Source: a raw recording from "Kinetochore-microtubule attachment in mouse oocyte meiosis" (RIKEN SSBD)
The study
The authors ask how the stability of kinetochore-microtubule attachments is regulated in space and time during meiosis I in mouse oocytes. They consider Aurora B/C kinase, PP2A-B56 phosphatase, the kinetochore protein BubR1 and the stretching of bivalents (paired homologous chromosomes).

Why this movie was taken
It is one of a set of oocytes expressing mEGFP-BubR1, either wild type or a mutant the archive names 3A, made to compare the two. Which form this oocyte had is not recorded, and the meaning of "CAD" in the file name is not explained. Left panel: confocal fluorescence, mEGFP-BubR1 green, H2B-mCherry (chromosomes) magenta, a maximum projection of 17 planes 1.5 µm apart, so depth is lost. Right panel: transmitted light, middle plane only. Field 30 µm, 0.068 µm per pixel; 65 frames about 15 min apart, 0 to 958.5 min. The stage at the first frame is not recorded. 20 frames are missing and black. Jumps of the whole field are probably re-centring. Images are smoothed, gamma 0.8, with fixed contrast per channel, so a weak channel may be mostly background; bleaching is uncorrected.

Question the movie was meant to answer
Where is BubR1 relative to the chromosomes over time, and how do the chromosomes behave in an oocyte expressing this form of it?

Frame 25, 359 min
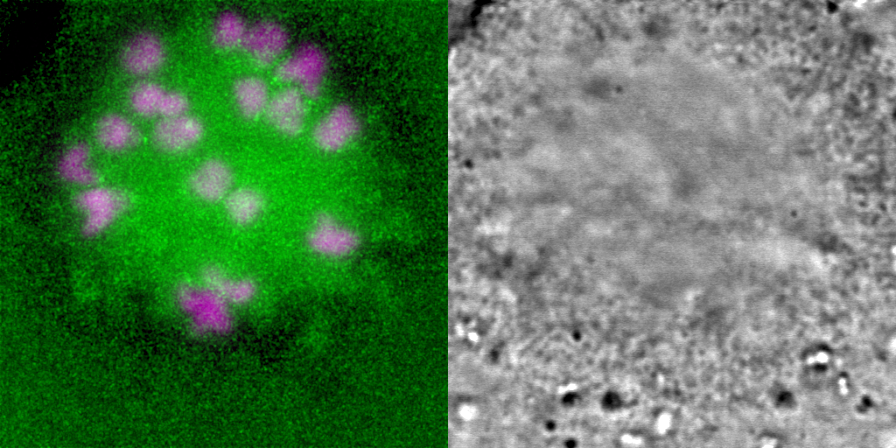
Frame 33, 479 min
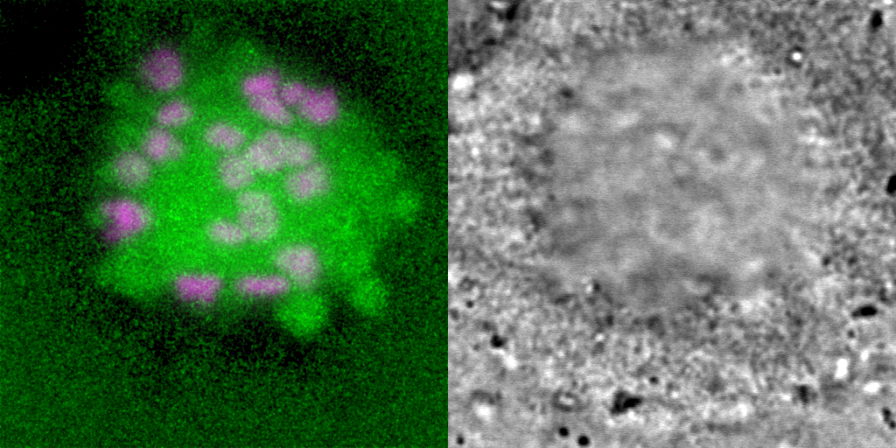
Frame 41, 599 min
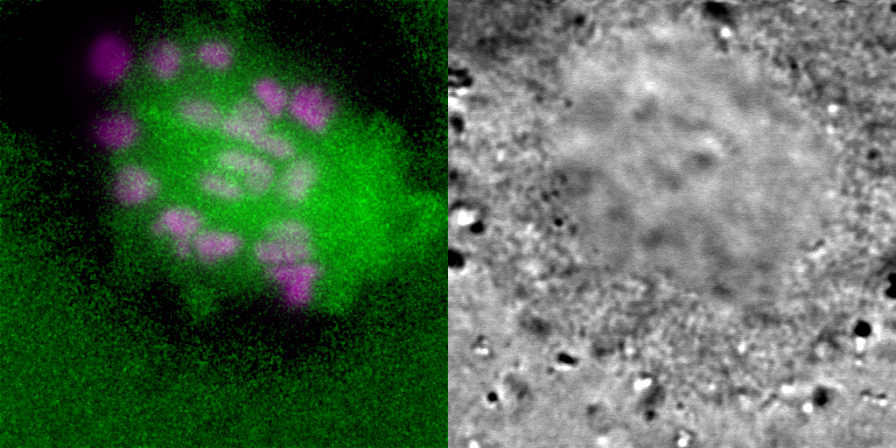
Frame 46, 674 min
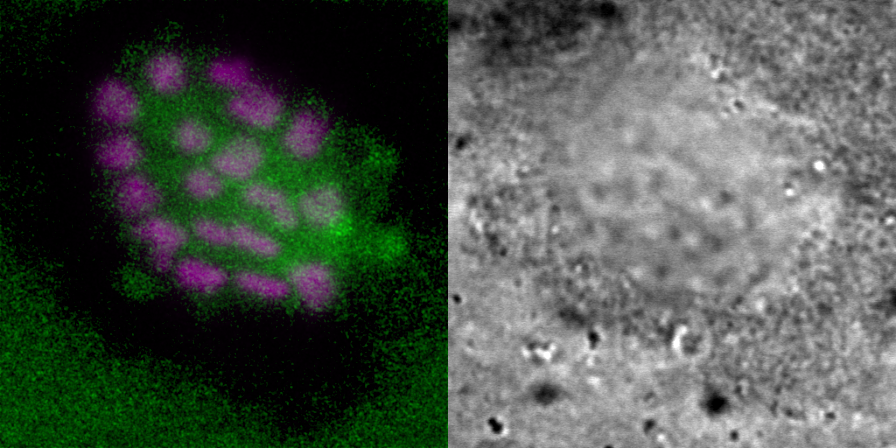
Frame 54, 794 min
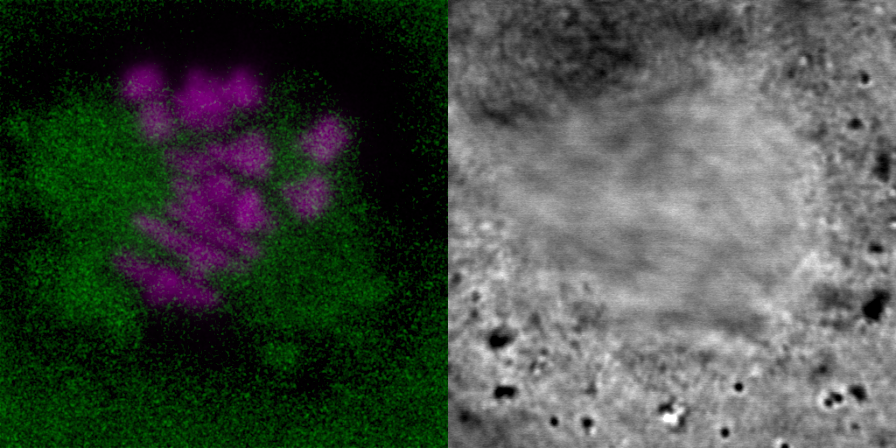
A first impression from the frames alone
The two spindle ends appear hours apart, after a long one-sided phase. The frames show one flank of the BubR1-rich domain cleared of bivalents by about 404 min and still free at 509-629 min, while bivalents keep lining the opposite rim. That opposite rim clears only around 719-764 min, and the bivalents then gather into a band. So the ball did not simply elongate symmetrically; one side looked pole-like about five hours before the other. Acentriolar spindles are known to pass from an apolar ball to a bipolar form by sorting microtubules. My inference is that here an intermediate, nearly monopolar state was stable for hours, and that making the second pole was the slow step. The notes report each clearing but do not treat them as a sequence. Microtubules are unlabelled and the projection could hide a second pole lying in depth.

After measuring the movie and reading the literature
Lopsided egg spindle slowly becomes two-ended
In one of four mouse eggs the chromosomes stayed crowded on one side of the presumed spindle for about three hours before both ends were clear, but the flattened, microtubule-free images cannot show whether a second end was made late.

What would decide this, a pole or microtubule marker in 3D, does not exist in these data. The lopsided sequence was seen once, in 1 of 4 oocytes.

In mouse oocytes the meiotic spindle begins as a ball without poles and lengthens into a two-ended structure. The first reader proposed that here one end formed about five hours before the other. The BubR1 haze stands in for the spindle.

The sequence is partly there. Bivalents crowd the left edge until about 689 min, while the right end carries a bivalent-free cap of 4.6-7.7 um at 509-659 min. A left cap appears at 719-749 min. The left/right GFP ratio dips to 0.22 at 659 min, reaches about 1 at 764 and overshoots. But the right side was partly occupied at 404-449 and again after 614 min, a lower-left gap existed at 404-479 min, and the GFP was already uneven at 270 min. The clear one-sided phase lasts about three hours.

Was there only one pole? Inner bivalents were already stretched, and 13 of 15 elongated inner objects at 584-614 min lay within 30 degrees of the later spindle axis. This suggests pulling from two sides, though recurring bivalents are counted and a single pole could give the same direction.

Could projection have made it? Partly. Left bivalents were dimmer during the one-sided phase, and the gradient follows the GFP imbalance (Spearman 0.68, n=20), as a tilted spindle might give. That proxy failed its controls: it barely responded when another oocyte's spindle visibly turned, and was as large in an oocyte with balanced ends. Tilt of a compact plate also cannot explain bivalents spread 17-18 um along the axis and 13 um across. Tilt is neither shown nor excluded.

My best account is slow, asymmetric bipolarisation with a dominant and a weak end, about 50%; tilt of an already bipolar spindle about 25%; uncongressed bivalents at an existing end about 15%; a true monopole about 7%.

None of the three other movies shows so long a phase; L9 has a milder imbalance gone by about 225 min. The construct is unknown and the cell is slow and dimming, so nothing can be assigned to BubR1.

The kind of event is known. Clift and Schuh (PMC4501430) described transient monopolar spindles that split unequally under PLK1 inhibition, and rarely in controls. Kif11-haploinsufficient oocytes show stretched inner and unstretched outer bivalents. What remains new is at most one long-lasting example. The dataset's abstract does not address pole order; the full paper was not reachable.

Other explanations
1. Already bipolar spindle tilted in z, left end deeper or cut by the stack, later rocking back. About 25%; projection could produce much of the sequence.
FOR: H2B falls toward the left by up to 1.5%/um at 584-629 min, about 0 at 689-719, reversed at 854-899; this follows the GFP imbalance (Spearman 0.70, n=33; 0.68, p=0.001, n=20 for frames 28-54). L9 turns to a near end-on view at frames 28-30, resembling L20 at 674-689 min.
AGAINST: the depth proxy failed its controls. In L9 during the visible turn the H2B slope was only 0.4-1.3%/um, no larger than in frames before it (up to 1.9); L17, with balanced ends, reached 2.6. The slope-GFP correlation is absent in L17 (0.02, n=16) and weak in L9 (0.38, p=0.10, n=20). In L20 frame-to-frame changes correlate weakly (0.36, p=0.13), and at a 0 deg axis the relation is 0.39, p=0.09. Blur shows no consistent gradient. Axial spread too large for a tilted compact plate.

2. Uncongressed bivalents lingering at a left end that already existed. About 15%.
FOR: inner bivalents stretched, left ones round (median 1.14-1.23); left ones lie beyond the GFP edge.
AGAINST: no left GFP lobe seen at 599-689 min.

3. Stable monopolar intermediate as the first reader proposed. About 7%, lowered by the inner stretching.

4. Optics or display. Under 5% as the whole cause. GFP p98 falls from 0.49 to 0.23 at 629-719 min as transmitted light darkens (139 to 131, later 104). This can alter lobe brightness, not bivalent positions.

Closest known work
PMC4501430 (Clift and Schuh 2015; opened, passages read): NEAREST. 95% of PLK1-inhibited mouse oocytes form transient monopolar spindles; the monopole splits unequally, a second smaller pole forms, and asymmetric spindles last 1.6 +/- 1.1 h. Control oocytes show brief asymmetric spindles, and rare controls with delayed MTOC fragmentation show transient monopolar ones. Same: one-ended, unequal, then two-ended, with delayed congression. Differs: labelled microtubules and MTOCs in 3D, PLK1 inhibited; here BubR1 expressed, no pole marker, 2D. Left as new: at most a long-lasting example in one BubR1-expressing oocyte of unknown construct.

PMC12457643 (Kif11 haploinsufficiency; opened, passages read): partially bipolarised spindle, inner bivalents stretched and outer not, anaphase delayed or blocked. The inner/outer difference resembles L20 at 584-614 min; no one-sided phase in the passages read.

PMC12214816 (MPS1; opened, passages read): bipolarisation delayed by MPS1 inhibition in proTAME; mEGFP-BUBR1-WT/3A used for NDC80 phosphorylation.

PMC7253481 (Prc1; opened, passages read): Prc1 loss delays bipolarisation; 3D aspect ratio above 1.2 is part of its bipolar criterion.

PMC5797964, PMC6063951: not opened, abstracts only.

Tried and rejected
- H2B brightness slope as a depth proxy: not validated by the visible L9 turn and noisy in L17; kept only as weak support for tilt.
- Blur as depth proxy: significant or borderline in only two frames (434, 494 min).
- Domain segmentation by Otsu: leaked at 659, 764, 794 min.
- Strict single-object elongation: 1-3 objects per frame, then an error; replaced by watershed objects.
- Axis choice: correlation falls from 0.68 (335 deg) to 0.39 (0 deg).
- WT versus 3A comparison: impossible, identity not recorded. L20 shows few distinct kinetochore GFP dots, unlike the other three, so it may differ in construct, expression or condition.

